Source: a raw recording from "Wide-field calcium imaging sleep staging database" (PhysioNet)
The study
A collection of GCaMP recordings of 12 mice, acquired at 16.81 Hz and scored by the authors in 10 s epochs as wake, NREM, REM or artefact. As its title says, it serves sleep staging from wide-field calcium imaging.

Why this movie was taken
It is one recording of many, not chosen for what it shows, so it may be uneventful. Mouse Ms4 is imaged live over the whole dorsal cortex; the front appears to be up. Grey level reports the GCaMP calcium signal as the authors processed it: mid-grey is baseline, white +0.9%, black -0.9%; outside the brain is black. One contrast is used throughout. The authors' scores for the six successive 10 s epochs are NREM, NREM, NREM, awake, awake, awake; the minute was picked to hold a change of state if there was one. There are 504 frames from 0 to 60 s (about 0.12 s apart), each the mean of 2, enlarged 4-fold. Scale, GCaMP version and genotype are not given. Single cells are not resolved. The whole-brain mean appears to have been removed, so shared slow waves are hidden and regions can look opposed.

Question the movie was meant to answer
Does the spatial pattern or timing of cortical calcium activity differ between epochs scored as NREM sleep and as awake, and if so, where and how?

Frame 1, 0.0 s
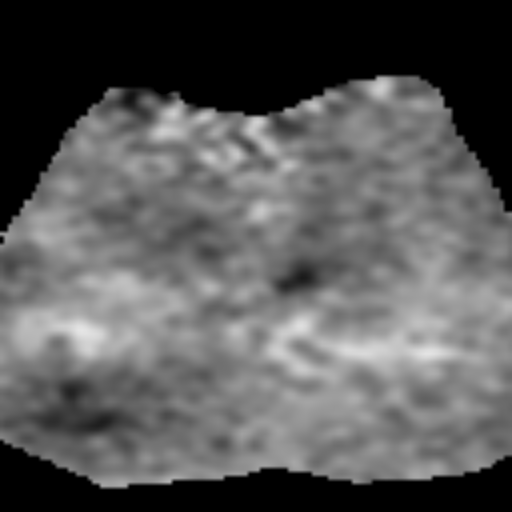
The dorsal cortex of a living mouse is being filmed through GCaMP, whose fluorescence rises when calcium enters active cells. Each pixel pools many cell bodies, dendrites and axons, so it reports population activity, and GCaMP's kinetics smooth out single spikes. Motor areas should lie toward the front, somatosensory cortex laterally, retrosplenial cortex along the posterior midline and visual cortex at the back, linked by thalamic, callosal and long-range cortical connections. In NREM sleep, other work shows cortical neurons alternating between depolarised, firing up states and silent down states, often as travelling slow waves. Arousal, through cholinergic and noradrenergic input, breaks this up and favours regional, behaviour-linked activity. The recording asks whether that change is visible here.

The authors score this epoch as NREM. Much of the cortex sits near baseline, while a posterior band in both hemispheres is modestly above the brain-wide mean. Behind it, the posterolateral cortex of one hemisphere is below the mean, without an equal partner opposite, as is a small patch beside the midline. Because the shared signal was removed, these are relative differences, and a cortex-wide up or down state would be hidden. Fine stripes near the frontal midline are probably vessel or motion residue. One frame cannot identify sleep.

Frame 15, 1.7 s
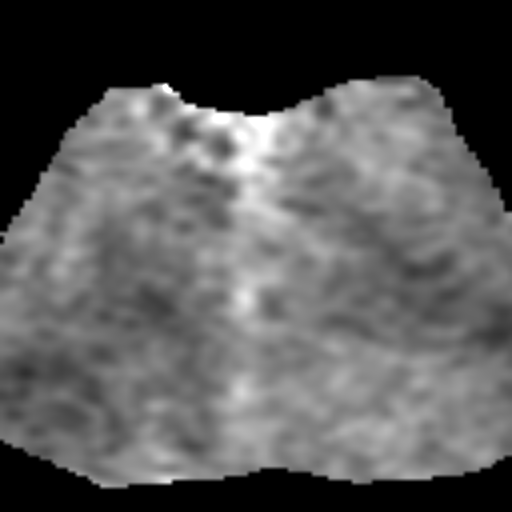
Posterior cortex loses its activity above the brain-wide mean over about a second and a half, while a narrow midline signal grows, still within NREM. The posterior band is present in both hemispheres but clearly stronger in one, stays high until about 0.6 s, then fades. A midline strip appears from about 0.7 s, overlapping the fading band, and by 1.7 s runs along almost the whole front-to-back axis and is strongest at the front. By then frontal cortex is also slightly raised on both sides, and lateral cortex on both sides has slipped below the mean.

The broad posterior swell has the timescale of a slow-wave up state, so it may be the regional remainder of one after the shared part was removed. Because band and strip overlap, this is a handover between regions; nothing travels visibly from one to the other. Medial motor, cingulate and retrosplenial populations could be activating late. The strip also lies where the sagittal sinus should run: if cortex on both sides entered a down state together, mean removal could make this neuron-poor vessel look active.

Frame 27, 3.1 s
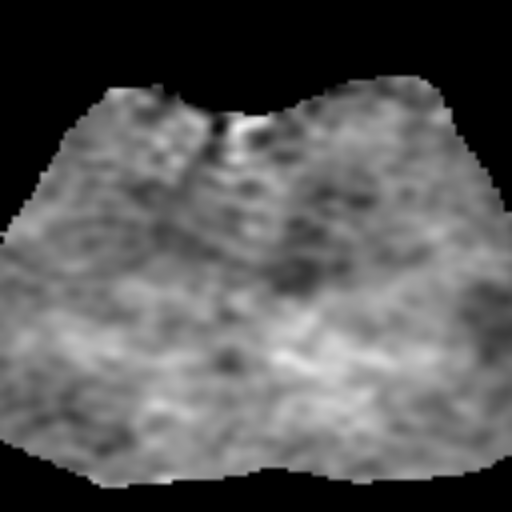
Posterior cortex, probably including visual areas, rises above the brain-wide mean in both hemispheres at once, and does so repeatedly within this NREM epoch. Paired patches appear near 2.1 s, fade by 2.4 s, are strongest near 2.6 s, and largely fade by 2.9 s. By 3.1 s a broader, more forward band has risen while medial frontal cortex dips, more in one hemisphere.

The roughly half-second spacing falls in the delta range, so these may be successive up states, aligned across hemispheres by callosal or shared thalamic drive. Their symmetry argues against vessel or motion residue. Lateral, probably somatosensory, cortex is below the mean on both sides at 2.1 and 2.6 s, but mean removal cannot show whether it is silent or only less active.

The midline strip weakens, returns faintly at 2.4 s between posterior rises, and is gone by 2.6 s. That timing fits the sinus explanation slightly better, without excluding medial cortex.

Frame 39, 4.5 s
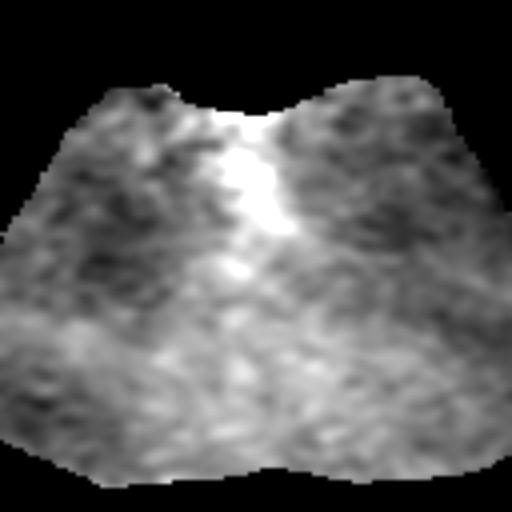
Lateral frontoparietal cortex, probably motor and somatosensory, falls below the brain-wide mean in both hemispheres while posterior cortex stays above it. The paired dips emerge around 3.6 s and are clear at 4.1 to 4.3 s. The posterior band stays raised throughout, for well over a second, while visual cortex adds two briefer paired rises near 4.0 and 4.4 s, again about half a second apart. In NREM this could mean that sensorimotor populations enter a down state while posterior networks remain depolarised, but mean removal leaves only the regional difference certain.

The frontal midline signal builds unevenly from about 3.3 s, then jumps beyond the display limit within a single 0.12 s step at 4.5 s, with a new oblique limb extending to one side. Its coexistence with the posterior band weakens my earlier timing argument for the sinus. The lateral dips do not deepen with the jump, and the ragged shape is unlike a cortical area, so vessel or tissue motion is a strong candidate. A local medial burst or a hidden cortex-wide drop could also start this abruptly. It is not evidence of waking.

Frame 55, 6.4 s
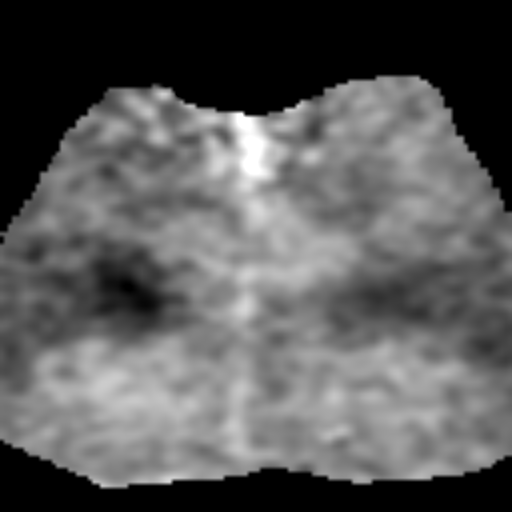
Relative inactivity shifts from frontal cortex to mid-lateral, probably somatosensory, cortex in both hemispheres, within NREM. The earlier dips soften by 4.9 to 5.1 s, although frontal cortex stays diffusely below the mean. It recovers around 5.8 to 6.1 s as new paired dips form farther back, deepening by 6.4 s and more strongly in one hemisphere. A down state spreading backward could produce this order, as could a separate somatosensory down state following the frontal one.

Posterior cortex falls toward the mean by 5.8 s, then visual cortex rises abruptly on both sides at 6.4 s, including the posterolateral area that had been low on one side. This probably marks another posterior up state, coinciding with the deepest somatosensory dip.

The oblique medial limb loses about four fifths of its signal within one 0.12 s step. Fast transgenic GCaMP6f needs about 140 ms to lose half (PMC4177405), so vessel or tissue motion explains the flash better than neurons firing. The frontal midline itself stays high throughout and widens again at 5.7 to 6.2 s, with a thin strip behind it; that persistence through changing lateral maps favours a sinus contribution.

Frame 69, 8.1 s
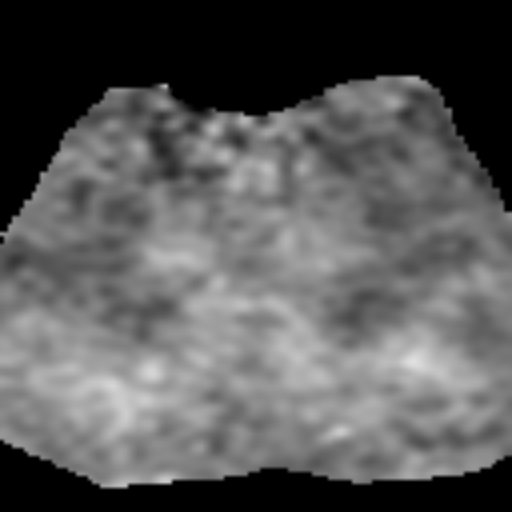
Somatosensory cortex completes its relative down phase in both hemispheres in steps, probably as its neurons return from a NREM down state. The paired dips are deepest at about 6.4 to 6.7 s, when the weaker side nearly catches up, and lose about half their depth by 7.0 s. Both sides then dip again at 7.1 s and recover gradually. Fast recovery followed by a shallower relapse is unlike simple GCaMP decay, so the relapse may be a second, weaker down state.

Visual cortex moves in the opposite direction on this timescale. It slips below the mean in one hemisphere by 7.0 s, rises briefly on both sides at 7.1 s as the somatosensory relapse occurs, falls again, and rises on both sides at 8.1 s. The two regions may be in alternating up and down states, although mean removal exaggerates opposition.

The midline strip breaks up by 7.3 s as regional contrasts flatten, so its persistence was weaker evidence for the sinus than I claimed. A compact frontal patch at 7.9 s fades by 8.1 s amid speckled flicker, which favours vessel or motion residue over a neuronal burst.

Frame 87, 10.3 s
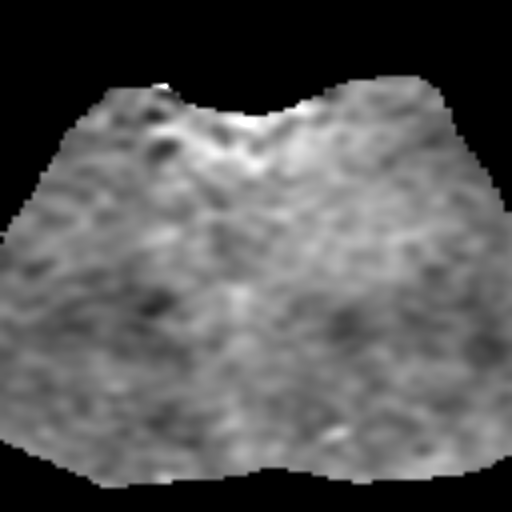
The cortex passes from a posterior-raised map to paired somatosensory dips, still within NREM, probably an up state and then a down state. At 8.3 to 8.5 s the posterior and parietal band is high and frontal cortex beside the midline rises weakly, more in one hemisphere. By 9.9 to 10.1 s somatosensory cortex dips on both sides, while visual cortex gives a brief rise at 10.0 s, stronger in one hemisphere. By 10.3 s the dips are shallower and frontal cortex is modestly above the mean on one side more than the other.

The front half of the midline darkens past the display limit for only about a quarter second at 8.4 to 8.5 s and is back above the mean one 0.12 s step later. A hidden cortex-wide up state seen against a neuron-poor sinus could turn it dark, but GCaMP would decay more slowly than this, so movement of vessels or tissue probably contributes. The trace is also ragged and oblique. At 9.5 s a bright strip runs along almost the whole midline shortly before the paired dips, as the sinus explanation allows. Bright curls at the front edge are probably vessel or motion residue.

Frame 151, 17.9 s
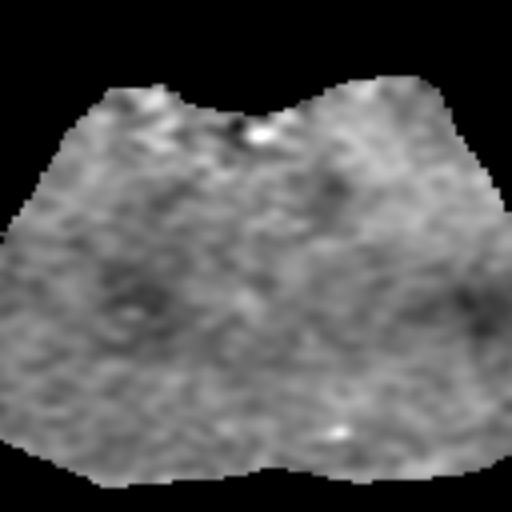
Posterior cortex is now relatively inactive and frontal cortex relatively active for most of eight seconds, reversing the earlier bias while the authors still score NREM. Parietal and posterolateral populations lie below the brain-wide mean from about 10.5 to 15.5 s, while frontal cortex is raised on both sides, more in one hemisphere, with a lateral rise mainly on that side near 13 s. Contrasts are weak at 14.1 s but keep this sign. A frontal advantage is therefore not by itself a sign of waking here.

Dips still shift within that bias. Somatosensory cortex falls in one hemisphere at 15.4 s while the other dips farther back; posterior cortex recovers briefly at about 15.8 to 16.2 s; parietal cortex then falls on both sides by 17.1 to 17.5 s, and lateral dips remain at 17.9 s as posterior cortex recovers. Local down states starting at different sites could explain this.

The fast paired visual rises are smaller and rarer than in the first ten seconds, and the posterior midline strip is largely missing. Slow-wave amplitude may be lower in this part of NREM. The compact frontal bright-dark pair and fixed posterior spot are probably vessel or motion residue.

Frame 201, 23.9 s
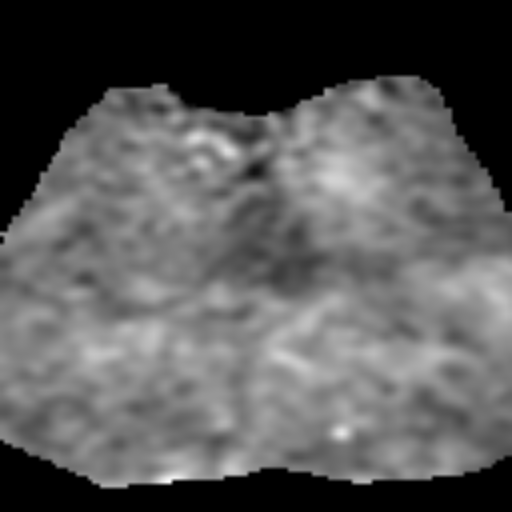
Frontal cortex keeps its relative advantage over posterior cortex as NREM continues into its third scored epoch, broken by brief posterior recoveries. The lateral dips largely fade by 18.8 s, posterolateral, probably visual, cortex is low on both sides at 19.9 s, and a broad parietal-posterior dip is present on both sides by 21.8 to 22.7 s. At 22.9 s visual cortex touches the mean for about a quarter second, then falls again, while somatosensory cortex is low, strongly in one hemisphere and only weakly in the other. Such asymmetry suggests that callosal coupling does not always bring both sides down together.

At 23.4 s visual cortex of that same hemisphere rises sharply, with little at the mirror site, and the raised zone shifts forward into parietal cortex within about half a second. A local up state starting in visual cortex could do this. By 23.9 s a parietal band is raised on both sides and medial cortex is low across the midline, probably including medial motor and cingulate areas. The frontal midline, by contrast, was bright from about 19.6 to 22.4 s. A medial down state or an inverted vessel signal could give the reversal.

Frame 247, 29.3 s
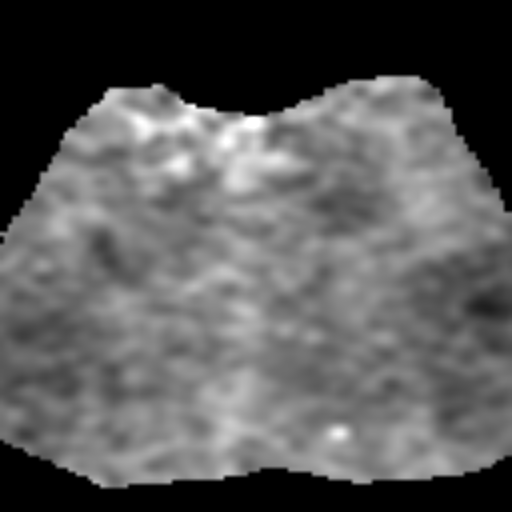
Posterior activity twice sweeps forward from visual into parietal cortex, still in NREM. The first parietal band, already forming, peaks on both sides near 24.3 s and fades by 25.2 s. Visual cortex then rises on both sides from 26.2 to 26.7 s, more strongly in one hemisphere, while frontal and lateral cortex dip. The raised zone moves forward to a parietal band by about 27.2 s, with a longer displacement in the more active hemisphere, as that hemisphere's visual cortex drops well below the mean. The second band peaks between 27.4 and 28.2 s and fades by 28.6 s.

The maps at 24.3 and 27.9 s match closely, medial dip included. A slow wave travelling from back to front could recur along the same route; visual-to-motor waves are a known mouse motif that becomes commoner as anaesthesia lightens (PMC5401891). Sharp oblique streaks inside the bands suggest that vessels contribute.

The posterior margin also darkens for several frames at 23.9 to 25.0 s and 27.6 to 28.3 s, after each sweep has begun, whereas this happened only in isolated frames before. That is probably slight tissue movement, possibly a partial arousal, though no behaviour is shown. The frontal midline brightens at 25.6 s between the bands.

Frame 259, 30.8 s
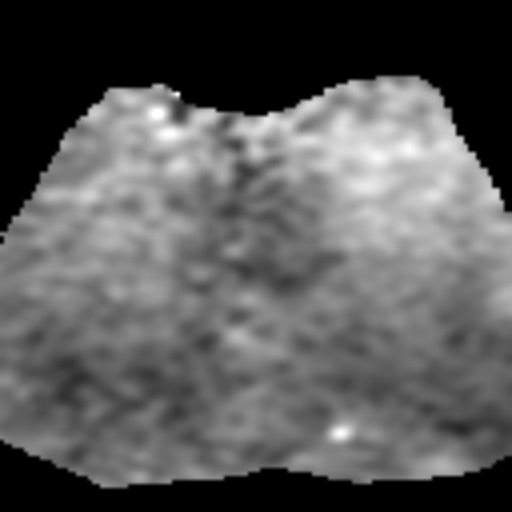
Posterior cortex, probably parietal and visual areas, keeps falling below the brain-wide mean and recovering across the boundary into the first epoch scored awake. Visual dips occur at 29.8, 30.3 and 30.8 s, deeper in one hemisphere at the first two, with partial recoveries halfway between. That half-second rhythm resembles the earlier NREM alternation, so probable slow-wave activity does not stop at 30 s. The score covers a whole 10 s epoch, and the animal may wake later within it.

Frontolateral cortex, probably motor and anterior somatosensory areas, then jumps above the mean on both sides within about a quarter second, to roughly 0.8% in one hemisphere and half that in the other by 30.8 s. It is the largest frontal event so far. Arousal or movement could drive it: in other mice motor cortex is most active in waking, and facial movements raise motor and somatosensory activity (PMC9653484). A strong frontal up state remains possible, and no behaviour is shown.

Medial frontal cortex darkens with it. The sinus could contribute, but the dark area spreads well into the more active hemisphere, so medial motor populations may also be relatively inactive.

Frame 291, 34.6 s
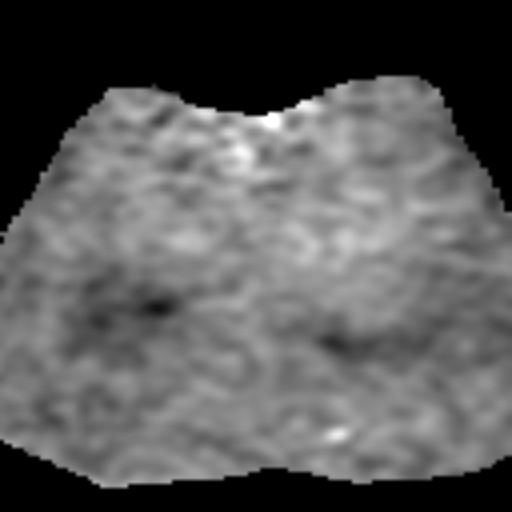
The frontolateral burst peaks at about 30.9 s and decays within roughly 0.7 s, leaving frontal cortex only modestly above the brain-wide mean on both sides. Parietal cortex stays mostly below the mean in both hemispheres: near it at 31.7 to 32.0 s, clearly low from 32.1 s, and deepest at 33.8 to 34.0 s as frontal cortex rises again. By 34.6 s the dip has shrunk to compact parietal patches on both sides. A sustained frontal advantage could reflect rising arousal, but a similar bias lasted seconds in NREM.

Visual cortex does not share the sustained dip. It is fairly flat for about two seconds, then rises on both sides near 33.6 s, falls at 33.9 s with parietal cortex, and rises clearly at 34.2 s while parietal cortex is still low. The half-second paired alternation seen in NREM therefore pauses or weakens and then returns within the epoch scored awake. Persisting sleep-like up and down states would explain this; so could waking visual activity at a similar rate.

The front edge passes the display limit in changing curls at 33.0 to 34.0 s, more likely vessel or tissue motion than a neuronal burst.

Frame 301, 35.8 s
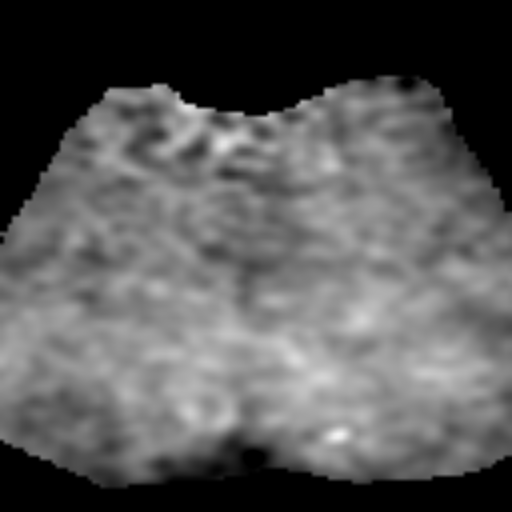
Posterior cortex, probably parietal, retrosplenial and visual areas, recovers from its long relative dip through a series of quick swings and becomes the more active region in both hemispheres. Posterolateral cortex of one hemisphere is low at 34.8 s, visual cortex rises on both sides at about 35.0 s, that same hemisphere falls again at 35.2 s with only a shallow dip opposite, and a posterior band then rises on both sides by 35.4 s and persists to 35.8 s. These swings, 0.35 to 0.5 s apart, extend the fast visual alternation seen just before. A train of posterior up states would fit, as would waking visual activity; similar alternation occurred in NREM, so it does not identify the state.

Frontal cortex keeps a raised patch in one hemisphere until about 35.5 s, then loses its advantage as the band completes. Medial frontal cortex darkens briefly at 35.0 s.

The compact parietal dips stay fixed until 35.0 s while surrounding activity changes, then fade. They may be local populations recovering late, but their sharp, narrow outlines leave a vessel contribution possible. The abrupt darkening at the posterior midline edge near 35.8 s is probably sinus or tissue motion, not neuronal silence.

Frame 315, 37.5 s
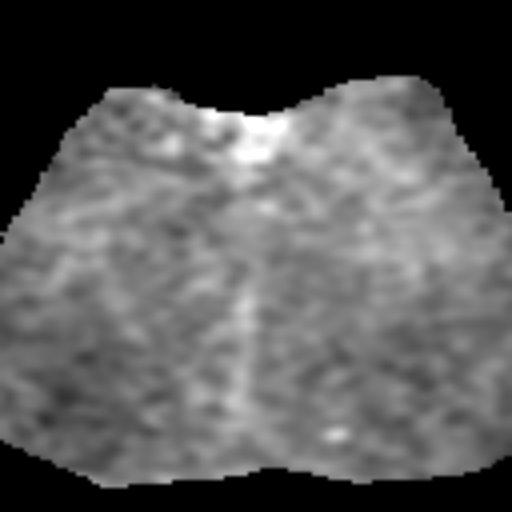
Relative activity moves forward through the cortex over about a second, in an epoch scored awake. The posterior band holds to 36.0 s, then weakens as lateral, probably somatosensory, cortex rises on both sides by 36.4 to 36.6 s. By 37.2 to 37.5 s frontolateral cortex is modestly above the brain-wide mean in both hemispheres and posterior cortex is below it. One hemisphere's posterolateral, probably visual, cortex falls first and deepest, from about 36.4 s. A back-to-front wave of depolarisation could give this order, as could separate populations activating in turn; the gradients are too shallow to show a travelling front.

The frontal midline passes the display limit from 36.6 s, and a narrow strip follows along most of the midline by 37.2 s. This resembles the NREM strips, so a hidden cortex-wide drop seen against the sinus may be recurring, and the score has not abolished sleep-like patterns. Arousal-related blood-volume change or movement remains possible, and medial frontal firing is not excluded.

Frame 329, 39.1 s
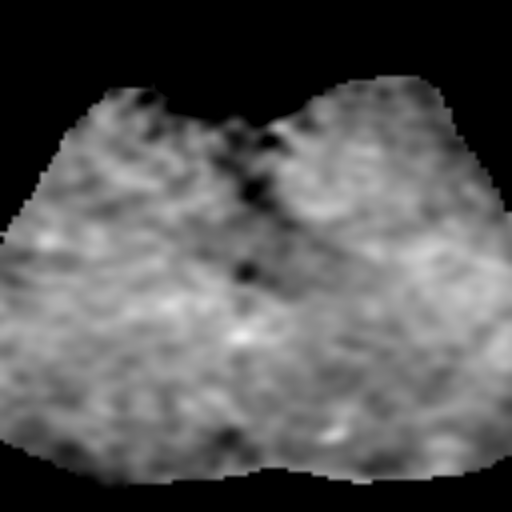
Frontolateral and lateral cortex, probably motor and somatosensory, stay above the brain-wide mean until about 38.7 s, strongly in one hemisphere and only weakly in the other, while the posterior dip fades and the midline strip disappears. This could be arousal- or movement-related drive in a waking animal.

The tissue then probably moves. At 38.8 s the whole posterior margin drops past the display limit with a scalloped outline and the front edge brightens; one 0.12 s step later, at 38.9 s, the margin is bright, medial cortex is high and parietal cortex is low on both sides; by 39.0 to 39.1 s the parietal dips are gone, lateral and parietal cortex are raised on both sides, and the medial signal is dark. It is the largest frame-to-frame change in the recording, and both margins take part. GCaMP in neurons would not swing this fast and return, so the parietal reversal should not be read as a down state giving way to an up state. Movement is plausible in waking, but no behaviour is shown.

The medial signal keeps its oblique limb and compact midline spot as it flips, which also favours fixed vessels or tissue. The similar oblique dark area at 30.8 s was therefore weaker evidence for medial motor inactivity than I suggested.

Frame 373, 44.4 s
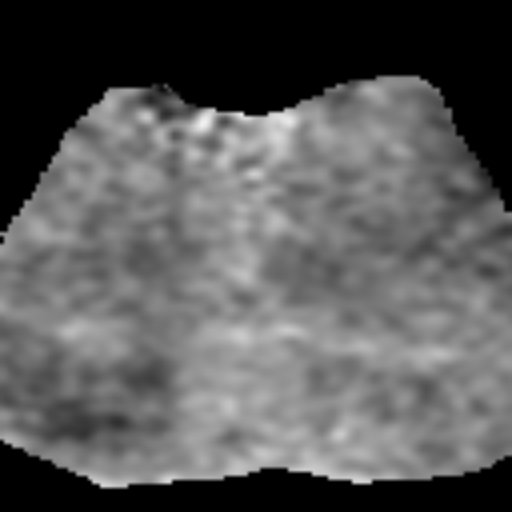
Frontolateral cortex, probably motor and anterior somatosensory populations, stays modestly above the brain-wide mean on both sides from 39.1 to 41.7 s, with lateral cortex strongest in one hemisphere near 40 s, while posterior cortex sinks, first opposite and then on both sides. This could be arousal- or movement-related sensorimotor drive as the second awake epoch begins. The posterior margin also darkens abruptly at 39.5 s, about 40 s and 43 s, so further small movements are likely.

The bias then reverses: one hemisphere's posterolateral cortex rises briefly at 42.6 s, a paired parietal band builds by 43.5 s, and by 44.4 s only that first hemisphere's posterolateral cortex is clearly low. Visual and parietal populations are still swinging, but fast paired visual rises are sparser than in the first awake epoch.

Medial cortex remains dark, with fluctuations, until about 43.9 s, through both the frontal and the parietal phase, and clears by 44.2 s. It lasted about five seconds, so it was not simply the end of a brief biphasic event. An arousal-related blood-volume increase around the sinus could absorb light there for that long; shifted tissue or lower medial motor activity remain possible.

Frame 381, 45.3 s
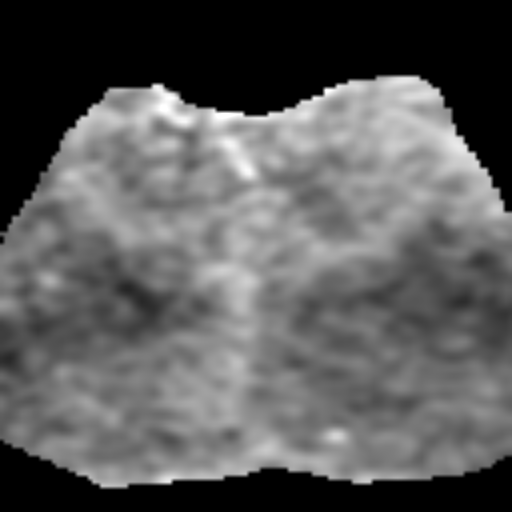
Somatosensory cortex, probably including its more posterior parts, falls below the brain-wide mean in both hemispheres as frontolateral, probably motor, cortex rises, within an epoch scored awake. The dips are faint at 44.5 s, paired by 44.7 s and deepen to about 45.3 s, compact in one hemisphere and broader in the other. The frontal rise starts along the front edge by about 45.0 s and is clear on both sides by 45.3 s.

The trough moves as it deepens: in both hemispheres its lowest point shifts backward by about a tenth of the imaged front-to-back length in under a second. A bilateral down state travelling backward would fit, and wave intrusions during resting wakefulness are known in mice (PMC5401891). Waking activation of motor areas, pushing the boundary back, could look the same in a relative map. The paired dips recall those at 6.4 s, but posterior cortex was raised then and is not now, so the match is only partial.

One hemisphere's posterolateral cortex recovers to near the mean by about 45.0 s as the posterior band weakens. A faint midline strip returns from about 44.3 s, as it did with NREM dips. The reversal from dark to bright makes a lasting blood-volume increase less convincing.

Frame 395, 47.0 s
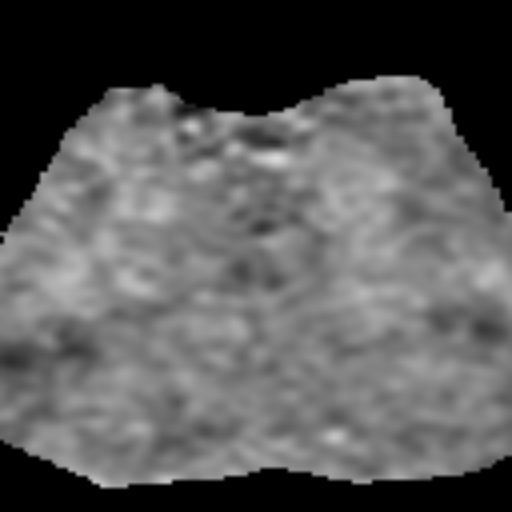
Frontolateral, probably motor and anterior somatosensory, cortex goes through a burst of relative activity lasting about a second, reaching roughly 0.6% in one hemisphere and 0.4% in the other at 45.8 to 46.2 s, while the somatosensory-parietal dips are at their deepest. Raised activity then spreads back into mid-sensorimotor cortex by 46.6 s and farther by 47.2 s, as the frontal edge falls to near the mean.

The trough itself behaves differently on the two sides. In one hemisphere it stays put and fills in by 46.6 s; in the other it steps farther back at about 45.8 s before fading. A slow wave moving from front to back would explain the advancing activity, as would the motor burst recruiting sensory cortex during movement, which in other mice raises both areas (PMC9653484). The unequal troughs argue for two populations recovering in turn at least as much as for one smooth bilateral wave. No behaviour is shown.

The midline strip fades by 46.5 s and its frontal part turns dark, as a neuron-poor sinus might when surrounding cortex reactivates. The sharp parietal slivers may be partly vascular.

